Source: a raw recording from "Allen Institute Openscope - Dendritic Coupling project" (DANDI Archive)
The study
Awake, head-fixed mice, free to run on a wheel, watch visual patterns while a dual-beam two-photon mesoscope images two depths of visual cortex at once. The project asks whether coupling between apical dendrites and cell bodies depends on how well visual input matches predictions.

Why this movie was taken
It is one recording of many, not chosen for what it shows, and may be uneventful. Male mouse 635489 (Cux2-CreERT2;Camk2a-tTA;Ai93, 162 days old), lateromedial visual area; layer 2/3 pyramidal neurons express GCaMP6f (brighter when calcium rises). Left: nominal 48 µm, aimed at apical dendrites, may include upper cell bodies. Right: nominal 188 µm, aimed at cell bodies. A bright cell can ghost at the same spot in the other panel. Gabor sequences run throughout (four 0.3 s images, 0.3 s blank, repeating every 1.5 s); pattern-violating ones at 7.8-13.5 s and 33.3-37.5 s. Mean running speed: about 0 until 10 s, 1-5 cm/s to 25 s, 0-1 to 30 s, 3-5 to 42.5 s, then 0-1. 160 frames, 0-50.18 s, each averaging three raw frames (9.5 Hz), so single images are barely resolved. Motion-corrected and denoised by the authors; fixed contrast set separately per panel, gamma 0.7; trimmed and shrunk; scale not recorded; may be rotated or mirrored.

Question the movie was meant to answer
Does activity at either depth change with regular or pattern-violating sequences or running, and how do the two depths compare?

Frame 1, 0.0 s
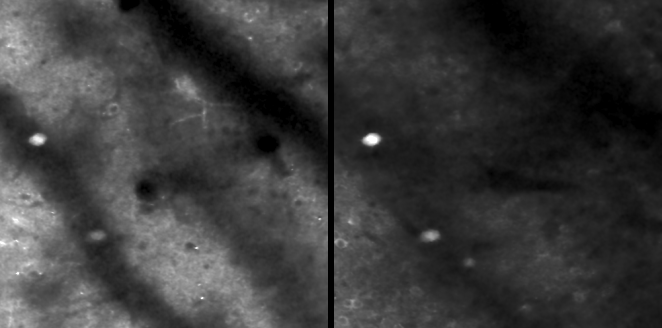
Layer 2/3 pyramidal neurons of the mouse's lateromedial visual area are filmed at two depths. Their cell bodies sum input arriving near the soma, while their apical tufts, nearer the brain surface, receive much of the feedback from higher areas. Spikes and dendritic depolarisation let calcium in, and GCaMP6f brightens within a fraction of a second and fades more slowly. If the cortex predicts its input, a pattern-violating sequence might engage tufts and somata differently, and running could shift the excitability of both.

At the start the mouse is still and watching regular sequences. Superficially, fine processes merge into a glowing neuropil, from which one branched dendrite stands out beside a large vessel; a few ring-shaped cell bodies, their nuclei excluding GCaMP, show that this plane is not purely dendritic. Blood vessels carry no indicator, so they appear as dark bands and round holes, probably surface vessels shading the tissue and vessels diving through it. Deeper, most neurons are dim rings, clearest at lower left, while two somata glow with filled nuclei. Both reappear fainter at the same spots above, so they probably belong to the deep plane and ghost upward. Their filled nuclei suggest sustained high calcium or heavy GCaMP expression, perhaps in stressed cells; one frame cannot separate these from activity.

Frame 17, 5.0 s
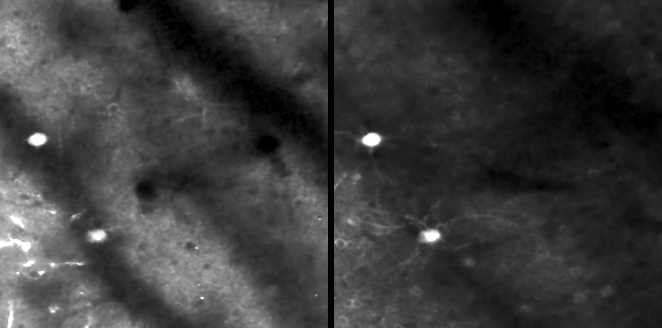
Two deep neurons fire strongly, most likely in bursts, and superficial dendrites light up within the same second. Both filled somata had faded since the start, the lower one most, then brightened sharply between 4.1 and 5.0 s. Calcium or resting GCaMP now outlines dendrites radiating from the lower cell and, faintly, the upper one. The nuclear fill therefore does not mean the cells are silent: heavy expression may persist, but they still signal.

In the superficial plane, a cluster of branches lower left of the vessel flares strongly. These lack an equally bright counterpart below, so they are probably true tuft branches. Most of the cluster reaches full brightness by 4.7 s, in step with the upper filled soma's jump, while the lower soma is still climbing at 5.0 s. The upper cell is therefore the likelier parent, with back-propagating spikes or shared input driving both compartments, but other cells could own these branches and the link is not traced. The somata there still look like ghosts.

Separately, a lower-right deep neuron flashed twice, near 1.6 and 2.8 s. Neuropil shows no matching rise, so activity is sparse. The mouse was still and sequences regular, so neither violation nor running explains it.

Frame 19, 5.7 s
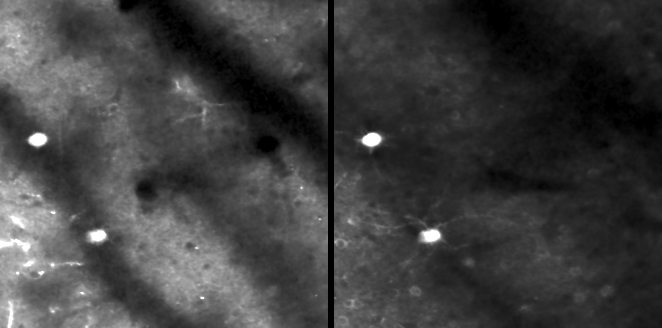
A different superficial dendrite is now active, while the earlier event decays below. Beside the large vessel, the branched dendrite and a nearby short process brighten together from 5.0 to 5.7 s. No bright counterpart lies at that spot in the deep plane, so this is probably genuine dendritic calcium. The two pieces may belong to one tuft, invaded by back-propagating spikes or driven by local input; its soma is not identified, so these remain open.

In the deep plane, the lower filled neuron's dendrites dim while its soma stays bright, and the soma's superficial ghost even strengthens. Thin dendrites, with their high surface-to-volume ratio, generally clear calcium faster, whereas somatic and nuclear calcium lags. A short process up and to the left of that ghost fades too, but it was at least as bright superficially as below, whereas ghosts here carry only about a fifth of the deep signal. It is probably a real superficial dendrite, like the larger lower-left cluster, which stays bright.

Neuropil at both depths rises by roughly a tenth over the same interval. That could be shared input, though slight axial motion or light spreading from the very bright cells could add to it. The regular sequences and the still mouse have not changed, so neither violation nor running explains the new activity.

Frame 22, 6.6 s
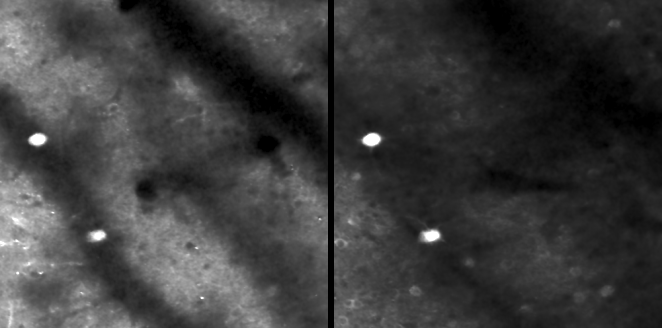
The active dendrites at both depths are clearing their calcium, with no sign of another burst in them. Superficially, the lower-left cluster dims steeply from 5.7 to 6.3 s and then more slowly; the branched dendrite beside the vessel peaks at 5.7 s and has lost about half its rise by 6.0 s. Pumps and exchangers probably remove the calcium, with GCaMP6f's own unbinding setting part of the pace. The cluster's brightest parts were clipped, so its apparent hold before 5.7 s could hide an earlier fall.

In the deep plane, the lower filled neuron's dendrites almost vanish while its soma remains bright, again fitting faster dendritic clearance.

Different deep neurons now take brief turns. One below the upper filled cell, which had already flashed at 4.7 s, fires again at 6.0-6.3 s and is fading by 6.6 s. Another, below the lower filled cell, peaks near 6.0 s, and a third appears near the upper right as the first fades. A faint superficial glow directly above the first is probably its ghost, not coupled tuft activity. This sparse activity still precedes both the violations and running.

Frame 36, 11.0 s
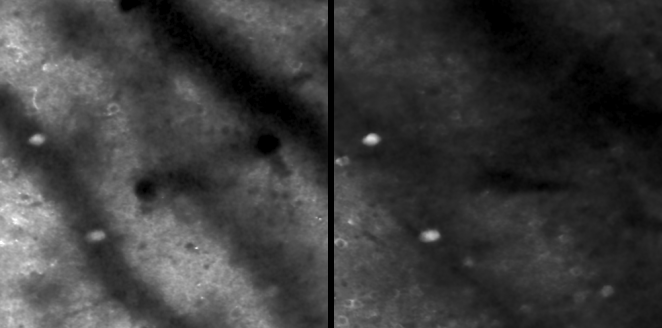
The two filled neurons now clear their calcium without another obvious burst. Their somata dim steadily over more than 4 s, far slower than a brief GCaMP6f transient usually decays, probably because heavy expression buffers calcium and the nucleus empties slowly. Their superficial copies fade alongside them, strengthening the ghost reading, and the lower copy probably falls first because the deep signal is clipped. The lower-left superficial cluster is back near its resting level by about 7.5 s.

Pattern violations begin at 7.8 s without a visible population-wide response at either depth. A few deep neurons do fire: one at lower right is already rising before 7.8 s and peaks at 8.8 s, one at the bottom edge flashes at 7.6 and 9.2 s, and one at upper left peaks at 9.8 s. A simultaneous superficial glow over the lower-right cell is probably its ghost. Two of these cells had begun before the first violation, so chance firing is as good an explanation as a response.

By 11.0 s a curved superficial process at upper left lights up without a deep counterpart, so it is probably a genuine dendrite, while a different deep neuron brightens near the left edge. Running had begun about 1 s earlier and violations continued, so neither cause can be isolated.

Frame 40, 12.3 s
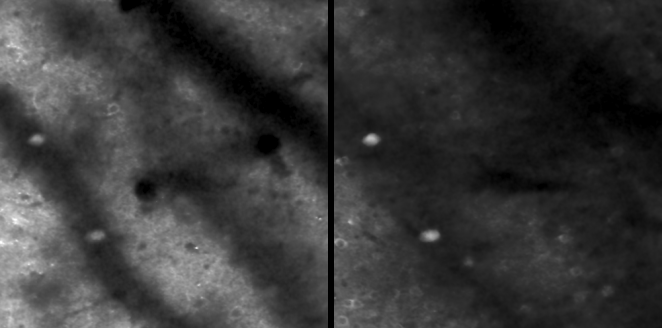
The cells that were active at 11.0 s are now clearing calcium, and no broad new response replaces them although violations continue and the mouse is walking slowly. In the superficial plane, the curved process at upper left loses most of its brightness within about a second. That is consistent with one brief dendritic event followed by calcium extrusion and GCaMP6f unbinding, rather than sustained input.

In the deep plane, the neuron near the left edge peaks at 11.4 s, then loses more than half its signal by 12.3 s. A superficial glow at the same spot strengthens at 11.4 s and fades with it, so it is probably a ghost rather than coupled tuft activity. The lower-right neuron also declines, and both filled somata continue their slow dimming.

Neuropil dims together at both depths, by about a tenth since 11.0 s. This is a fall, not the shared rise expected if violations or walking excited the tissue broadly, and similar swings occurred earlier at rest under regular sequences. Less synaptic drive, slight axial motion or more light-absorbing blood could each produce it. Changes in a few cells or small, stimulus-locked responses could still be missed by eye.

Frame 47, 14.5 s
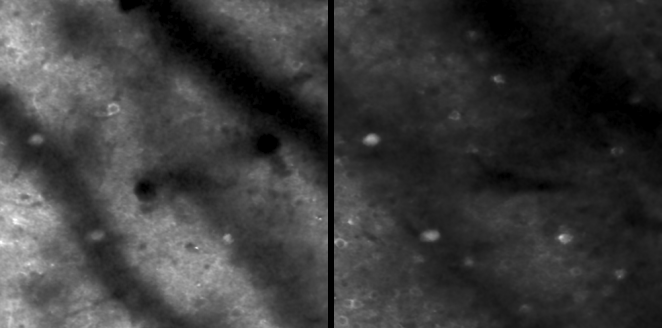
Several deep neurons become active within about a second, soon after regular sequences resume at 13.5 s. One in the upper half peaks at about 13.6 s, as the switch occurs, and by 14.5 s at least four more scattered somata have brightened, the lower-right one most strongly. This is the clearest multi-cell recruitment so far, but it remains sparse. The surrounding neuropil rises with it at both depths, by about 15% from its low at 12.6 s, so these cells may be firing within a broader upswing of input. Release from the violations, a preferred Gabor image, slow walking or chance could all explain it, and slight axial motion could contribute to the neuropil change; one transition cannot separate them.

Superficial cell bodies also fire. One ring near the upper right brightens by 12.9 s and is fading by 13.3 s. Another, at upper left, flares between 13.3 and 13.9 s, straddling the switch, and loses most of its signal by 14.5 s. Its nucleus stays dark and the nearest deep soma is offset and does not fade with it, so this is probably a genuine burst in an upper neuron, not tuft activity. A superficial spot over the lower-right neuron appears with it and is probably its ghost.

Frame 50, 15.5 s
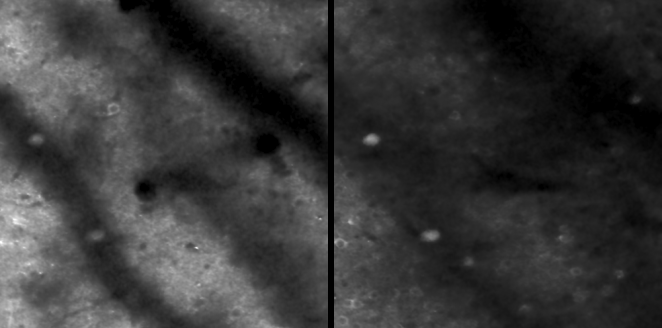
The deep neurons recruited around 14.5 s fired only briefly. Most clear their calcium within about a second, at different times. The upper soma is already fading by 14.8 s, and the brightest lower-right cell falls steeply by 15.1 s, its superficial copy vanishing with it, which supports the ghost reading. This quick decay suits short bursts in cells with ordinary GCaMP6f levels, unlike the two filled somata, which barely change.

Two other deep neurons peak later: one farther toward the lower right at about 14.8 s, and one near the right edge, beside the vessel shadow, at 14.8-15.1 s. Staggered turns argue against a single synchronous volley. Different cells could prefer different images in the sequence, but without repeats locked to stimulus phase, chance or slow walking remain possible.

Superficially, the upper-left cell settles to a faint ring, probably residual calcium or resting indicator, and no new dendritic event stands out. Neuropil at both depths falls by about a tenth as these cells go quiet, undoing most of its rise before 14.5 s. Brief shared input that has now ended would fit, but motion or blood-related dimming could look the same.

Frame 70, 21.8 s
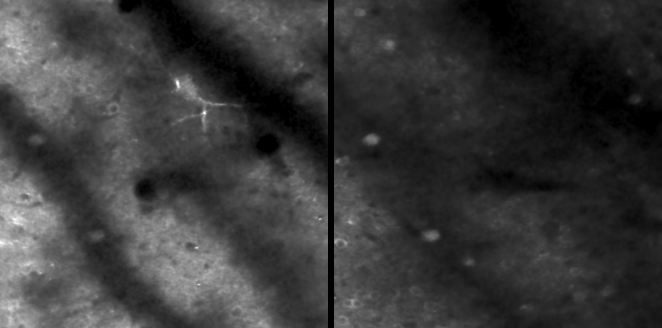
The branched dendrite beside the large vessel fires abruptly and across its whole visible arbor. From about 18 s it glows only faintly, perhaps from weak input; calcium then starts to climb at 20.8 s and jumps about fivefold to its peak at 21.1 s. The main branches, the curved side branch, segments farther along the vessel, an isolated spot below the branches and the nearby short process all light together. By 21.8 s the distal pieces have almost cleared while the junction and short process are still fading. Such a fast, arbor-wide rise suits a spike burst invading the tuft or a regenerative dendritic event, and the shared timing strengthens the idea that the pieces belong to one cell. A deep upper-left neuron rises almost in step and peaks at 21.5 s, but it showed no such rise with the 5.7 s event, so it is a weak candidate for the parent.

In the deep plane, a neuron below the lower filled cell peaks near 16.4 s, with a superficial ghost. Two neurons at upper left appear by 17.7 s and remain active, while one at lower right stays bright until about 19.6 s, then fades. A right-edge neuron peaks at 19.3 s and clears over several seconds.

The mouse walks slowly through regular sequences, so strong tuft activity needs no violation; its earlier appearance at rest shows that it does not require running either.

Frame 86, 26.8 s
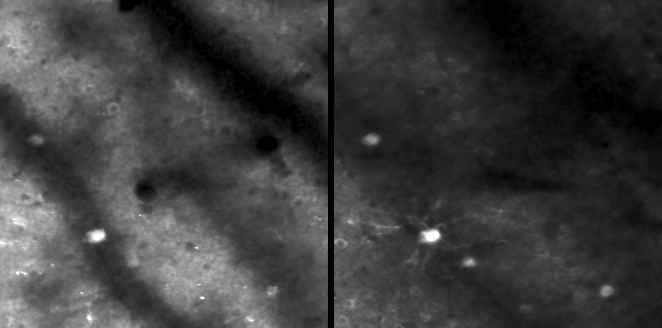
The lower filled neuron fires again, and a superficial branch below it rises and falls with it. Its soma brightens by 25.2 s, dips slightly at 25.9 s, then brightens strongly by 26.8 s, when calcium lights dendrites all around it. A short vertical superficial branch follows the same two steps, peaking at 25.2 and 26.8 s, with no matching bright structure below. Near 5 s this branch had flared only weakly, while the large lower-left cluster had blazed; now the cluster stays near rest apart from a few spots at 25.2 s. The vertical branch is therefore probably this cell's tuft, invaded by back-propagating spikes, and the cluster probably belongs mainly to another cell, though shared input remains possible and the sampling cannot show which compartment leads.

The upper filled neuron rises only modestly around 25.9 s and dims as the lower one surges, so the two are not locked together. Two other deep neurons, one beside the lower filled cell and one at lower right, also brighten by 26.8 s, and neuropil rises by about a tenth at both depths.

Earlier, the branched dendrite beside the large vessel loses most of its calcium by 22.7 s, while a left-edge deep neuron stays active from about 22 to 24 s.

Sequences are regular and the mouse has nearly stopped, so neither violation nor sustained running is needed.

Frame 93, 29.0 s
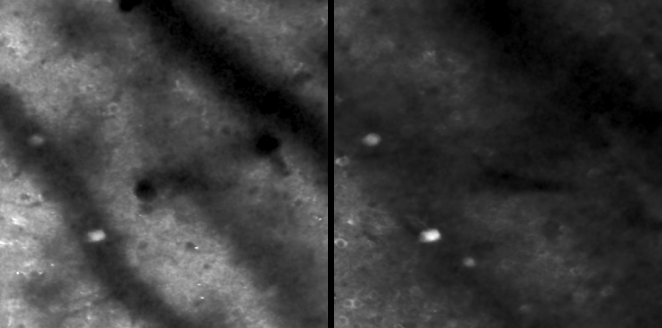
The lower filled neuron is clearing the calcium from its burst, and its thinnest compartments finish first. Its distal dendrites stay lit at 27.1 s, break up by 27.5 s and are nearly gone by 27.8 s. Short proximal stumps last somewhat longer, and the soma is still bright at 29.0 s. This outward-to-inward order fits faster extrusion in thin branches, although thicker ones also hold more indicator and stay detectable longer. The superficial vertical branch that flared with this cell halves by 27.1 s and is near its resting glow by 27.5-27.8 s. The candidate tuft and basal dendrites therefore share their decay as well as their rise, with no sign of a prolonged plateau confined to the tuft.

The lower-right deep neuron and its ghost lose most of their signal by 27.8 s, while the neuron beside the filled cell dims more gradually. Two left-edge deep neurons take turns: one peaks at 28.4 s, and another a little below it begins to brighten as the first fades. Such staggered, sparse activity continues through regular sequences while the mouse is nearly still.

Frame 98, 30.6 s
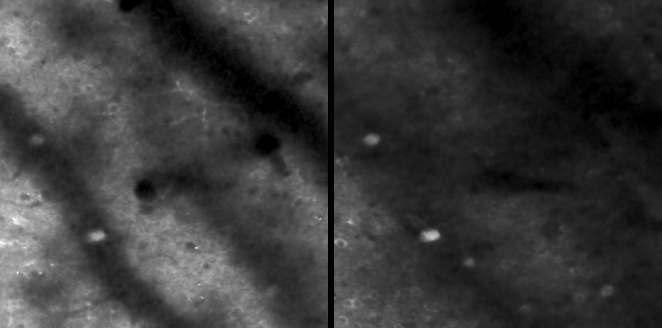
A superficial cell body fires while the branched dendrite beside the large vessel shows only a weak calcium rise. The ring-shaped upper neuron beyond the vessel, near the upper right, brightens at 30.0 s, peaks at 30.3 s and has lost most of its signal by 30.6 s, with no deep counterpart. Its dark nucleus and quick decay suit a brief burst in a genuine upper cell.

The branched dendrite's branches emerge faintly by 29.4 s, are clearest at 29.7-30.0 s and are fading by 30.6 s. The rise is roughly a tenth of the one at 21.1 s and does not reach the distal segments, so weak local input or a few back-propagating spikes could explain it. No deep soma clearly shares this time course, so its parent cell may lie outside both planes.

In the deep plane, the left-edge neuron peaks at 29.7 s and fades, and a lower-right neuron is faint at 29.7 s and clearer by 30.3-30.6 s. The lower filled soma keeps clearing its calcium.

Sequences are regular. The dendrite brightened before the mean speed picked up around 30 s, so sustained running did not start it; the two somatic events span that change, leaving their cause open.

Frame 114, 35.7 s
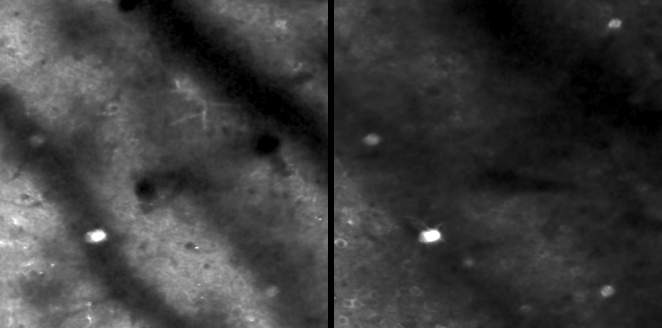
The branched dendrite beside the vessel fires an arbor-wide event just before the violations, and the lower filled neuron fires two bouts around their onset. The dendrite brightens at 32.2 s, peaks at 32.5-32.8 s with the short process, side branch and isolated spot, and falls steeply by 33.1 s, as expected from a short burst or regenerative event; a weak glow then persists.

The filled neuron's soma climbs from 31.9 to 33.1 s with only short nearby dendrites lit, dims through 34.7 s, then flares again at 35.0-35.7 s. The superficial vertical branch barely changes in the first bout but flares strongly at 35.0-35.3 s, clearing by 35.7 s. So some somatic bouts apparently fail to raise detectable tuft calcium. In layer 5 cells of primary visual cortex, about 40% of somatic events fade before the tuft, probably those with low-frequency spikes [PMC6974354]. The dendrite beside the vessel fired at 21.1 s without this neuron, so their overlap here does not make them one cell.

The lower-right deep neuron peaks near 31.6 and 32.8 s, nearly vanishes by 34.1 s and returns by 35.7 s, when an upper-right neuron also brightens; both have probable superficial ghosts. Activity wanes just after the violations begin at 33.3 s, so this later recruitment is no clear onset response, and faster running confounds it.

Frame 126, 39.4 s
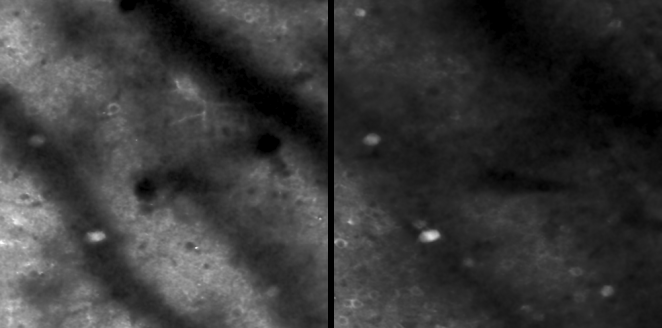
The branched dendrite beside the large vessel fires a sharp, brief event without a matching burst in the lower filled neuron. Its calcium ebbs to 37.9 s, jumps at 38.2 s, peaks at 38.5 s as a side branch toward the vessel also lights, and is nearly back to its earlier glow by 39.4 s. That suits a short burst or local dendritic spike followed by rapid clearance. The rise is smaller than at 21.1 s and hardly reaches the segments farther along the vessel. The neighbouring short process again flares in step. The filled soma pauses in its decline around 38.2 s, a small bump at most, with no strong new dendritic signal, which gives little support for a fixed link between them.

Deep neurons keep taking turns: the upper-right cell fades by 36.9 s, a right-edge cell peaks at 37.2 s, and an upper-left one brightens from 37.6 s. Two more faint somata emerge by 39.4 s, one beside the filled cell and one near the lower-right neuron, which peaks near 37.6 s and then dims.

The dendritic event follows the return of regular sequences at 37.5 s, but similar events occurred without that switch, and the mouse runs throughout.

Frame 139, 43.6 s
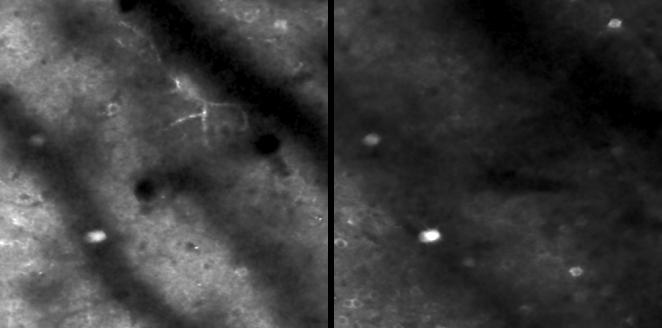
The branched dendrite beside the large vessel fires abruptly again, and calcium spreads through much of its visible arbor. It is near its resting glow at 42.9 s, then by 43.6 s it lights together with the neighbouring short process, the curved side branch and a thin process continuing along the vessel. As near 21 s, this near-simultaneous spread favours one tuft, probably invaded by back-propagating spikes or a regenerative dendritic event. Its soma remains unidentified.

The lower filled neuron burst earlier: from 41.0 to 41.7 s its soma and surrounding dendrites brighten, but most dendrites fade by 42.3 s while the soma clears slowly. The superficial vertical branch below it flares with the soma, peaking at 41.3 s and clearing within about half a second. It has now flared with the bursts near 25.2, 26.8, 35.3 and 41.3 s, which strengthens its assignment as this cell's tuft, although shared input remains possible. The large lower-left cluster again stays quiet, so it probably belongs mainly to another neuron.

Two superficial somata flare at 40.7 s with dark nuclei and no deep counterparts, so these upper cells probably fired brief bursts. Deep upper-right and lower-right neurons follow, each with a probable ghost.

Sequences are regular; the dendrite's event comes after running slows around 42.5 s, but its earlier events needed no such change.

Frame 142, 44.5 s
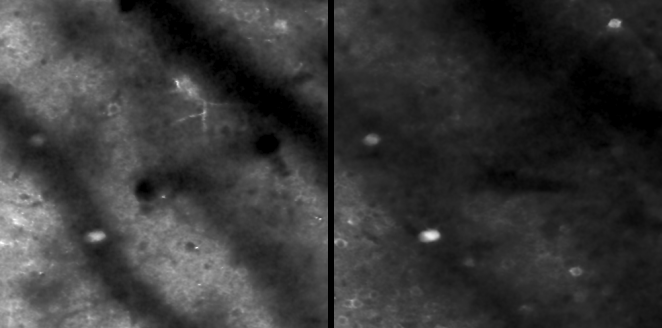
The branched dendrite's calcium event peaks across its whole visible arbor at 43.9 s, then clears from the thinnest branches first. At the peak, the process along the vessel, the neighbouring short process, the side branch and the main branches are all bright. The vessel-side process is faint by 44.2 s and gone by 44.5 s, while the branch point and short process remain lit. One rapid, arbor-wide rise followed by prompt decay suits a short burst or regenerative dendritic event better than scattered synaptic inputs.

A blurred oval glow joins the two pieces, peaks about 0.3 s later and fades more slowly, like a thicker compartment. It is probably an out-of-focus trunk, or perhaps the soma of an upper cell, so the parent may lie close to this plane.

The deep lower-right neuron also peaks at 43.9 s with its probable ghost, but their earlier time courses differed, so coincidence is likely. Neuropil at both depths rises and falls by about a tenth around the same moment, as it has done several times without this dendrite, so the swing does not identify a shared trigger. Sequences are regular and the mouse is near rest.

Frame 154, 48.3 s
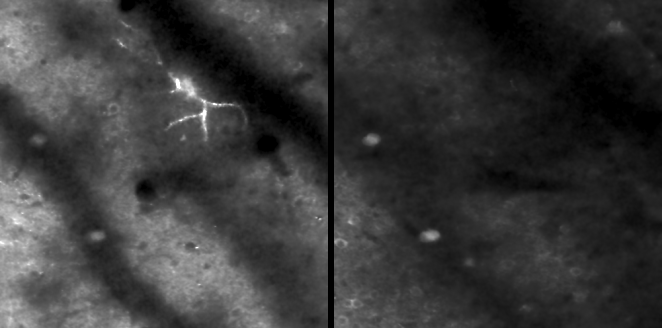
The branched dendrite beside the large vessel fires again, after resting for about 3 s. Its calcium ebbs to a faint outline by about 45.8 s and stays there through 47.7 s, then the main branches, side branch and neighbouring short process all blaze by 48.3 s. Separate segments farther along the vessel and an isolated spot below the branches light too, probably parts of the same tuft crossing in and out of the plane. This again fits an arbor-wide spike burst or regenerative event; the sampling cannot show where it began. The blurred oval glow, which outlasted the thin branches' earlier decay, brightens with them, supporting a thick trunk or nearby soma.

No deep soma rises in step. The lower-right neuron has faded by 45.8 s, the upper-right one dims gradually, and the lower filled soma keeps clearing calcium. This separates the dendrite from these cells but cannot show it uncoupled from its unidentified soma. Sequences are regular and the mouse is nearly still, so neither violation nor sustained running is needed.

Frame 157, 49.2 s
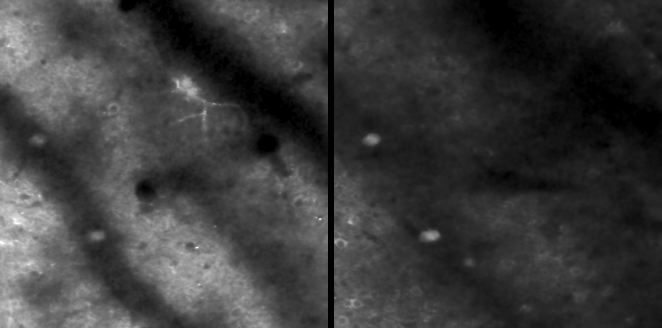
The branched dendrite is clearing calcium from its latest event, with no second burst. Its distal pieces go first: the segments farther along the vessel and the isolated spot below the branches dim by 48.6 s and almost vanish by 48.9 s. The main branches shrink to thin lines by 49.2 s, while the oval glow stays brightest. The same order followed the 43.9 s event, so it probably reflects faster extrusion in thin branches and slower clearance in a thick trunk or nearby soma, although brighter structures also stay detectable longer. The shared decay supports one cell and gives no sign of a prolonged plateau.

In the deep plane, the upper-right neuron keeps fading and the two filled somata barely change, so none follows this dendrite. Neuropil at both depths drifts up by several percent as the dendrite fades, so the two are not tied together. Across the recording, this dendrite fired during rest, running and regular sequences, so neither running nor violation was required, but a handful of events cannot exclude modulation by either.

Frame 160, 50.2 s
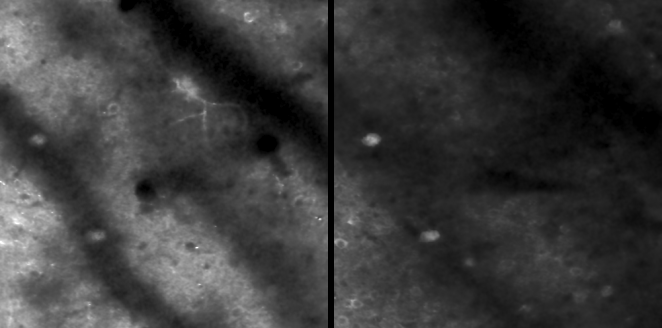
A superficial cell body fires while the branched dendrite slowly clears the last of its calcium. The upper neuron, beyond the large vessel, is dim at 49.5 s, shows a bright ring with a dark nucleus by 49.9 s, and begins to fade by 50.2 s. The deep plane shows nothing at that spot, so this is probably a genuine brief burst in an upper cell. A small process at upper left also brightens at 49.9 s, but only in that image, so it is weak evidence of dendritic activity.

The deep upper filled neuron also fires, modestly, for only the second time since its early burst: its soma brightens by about a third at 49.9 s, with its superficial ghost, while the lower filled neuron dims. The dendrite's branches and oval glow fade only slightly, a slower tail after the quick initial fall. One deep lower-right neuron is brighter at 50.2 s and the upper-right one strengthens again.

The mouse is nearly still and sequences are regular. The recording ends as it ran: sparse, staggered activity at both depths, with no obvious population-wide response to violations or running, though two violation periods and visual inspection cannot exclude small effects.

